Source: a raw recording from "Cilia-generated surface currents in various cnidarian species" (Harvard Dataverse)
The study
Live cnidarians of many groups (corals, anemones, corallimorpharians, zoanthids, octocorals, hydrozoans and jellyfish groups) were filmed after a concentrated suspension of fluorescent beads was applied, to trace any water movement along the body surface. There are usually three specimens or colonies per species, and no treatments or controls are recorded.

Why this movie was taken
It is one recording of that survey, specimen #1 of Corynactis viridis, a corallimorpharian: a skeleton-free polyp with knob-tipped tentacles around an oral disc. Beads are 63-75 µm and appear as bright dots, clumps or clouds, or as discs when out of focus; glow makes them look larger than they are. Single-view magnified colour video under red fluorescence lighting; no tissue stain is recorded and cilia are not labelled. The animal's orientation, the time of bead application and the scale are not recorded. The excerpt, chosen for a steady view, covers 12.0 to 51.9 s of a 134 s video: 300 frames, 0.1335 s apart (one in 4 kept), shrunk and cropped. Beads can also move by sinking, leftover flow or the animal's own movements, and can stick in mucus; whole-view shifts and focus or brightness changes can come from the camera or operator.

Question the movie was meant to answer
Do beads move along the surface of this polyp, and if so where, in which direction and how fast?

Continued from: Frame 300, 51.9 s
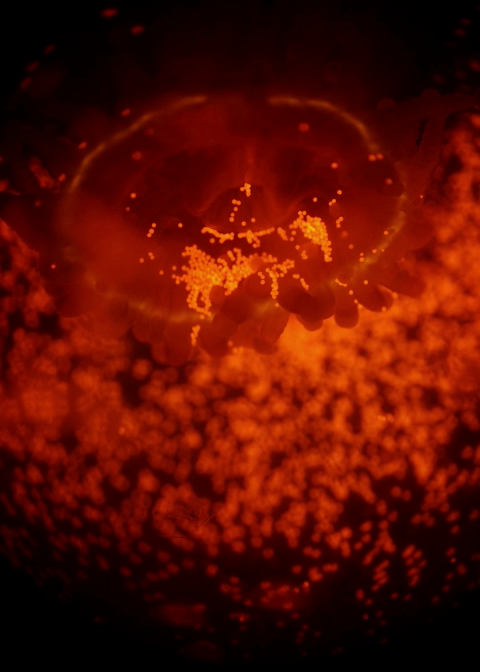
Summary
This expanded polyp collects particles in a groove around the base of its mouth swelling, then hauls them up in packets, while parts of its outer disc move beads outward. Epidermal cilia pulling mucus are the probable motor; neither is visible. At 12.0 s beads lay scattered and clumped on the near disc, and the swelling was almost bare. From the start, beads on one outer flank crept toward the margin while others slid to the swelling's base, where a string formed by 21.6 s. Until about 28 s single beads crossed the swelling's near face both ways, some emerging from behind the crest and sliding down, others climbing and vanishing there. Then upward transport dominated: packets climbed at about 32, 35–37, 42–44, 45.5 and 50.6 s, with some beads sliding back at 47–48 s. About twenty beads lay on the face near 37 s and fewer than ten by 48–49 s, as beads slipped behind the crest. No swallowing was visible. Muscles drew the near disc and tentacles inward by up to about ten bead widths, mostly after 30 s, nearly stopping by 50 s. Much faster haze passed without carrying the disc beads.

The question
Largely answered. Beads move along the surface in two zones. Near the mouth they slide inward to the swelling's base at roughly one bead width per second, then climb its near face toward the crest. Packets start at about 4–6 bead widths per second and slow to less than one; one single bead reached about ten. With 63–75 µm beads, 4–6 bead widths per second would be roughly 0.25–0.45 mm per second, uncertain because of glow and the oblique view. On the outer flank beyond the side clump, beads creep outward at about 0.3 bead width per second, at most about 0.9, weakening after about 36 s. The large clumps mostly ride the contracting tissue. In recordings of the other two specimens, beads over the central disc also converge on the mouth and most disappear there within 50 s, which supports ingestion in this species. The far disc remains unresolved, and the movie cannot prove that cilia drive any of it.

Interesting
1. The mouth region takes beads up in bursts: about five packets leave the basal string, with single beads between them. Mucus strands may need to build up before cilia can lift them, or folds may open periodically. I am fairly sure of the bursts, unsure of the cause. Longer recordings with labelled mucus and high-speed imaging of cilia could test this.

2. Beads travel both up and down the swelling, sometimes at the same moment. Neighbouring folds may carry opposing ciliary tracts, an eddy may turn over the mouth, or the mouth may eject some beads, as seen in black corals (PMC13319206). The two-way traffic is clear, its source is hidden behind the crest. Comparing plain and food-coated beads from directly above would help.

3. Scattered near-disc beads become compact patches by 36.0 s while the near disc contracts beneath them. Mucus may bundle the particles and muscle bring them closer to the groove. The packing and the contraction are clear, their link is uncertain. Mucus removal and a muscle relaxant, checked for effects on cilia, could separate the contributions.

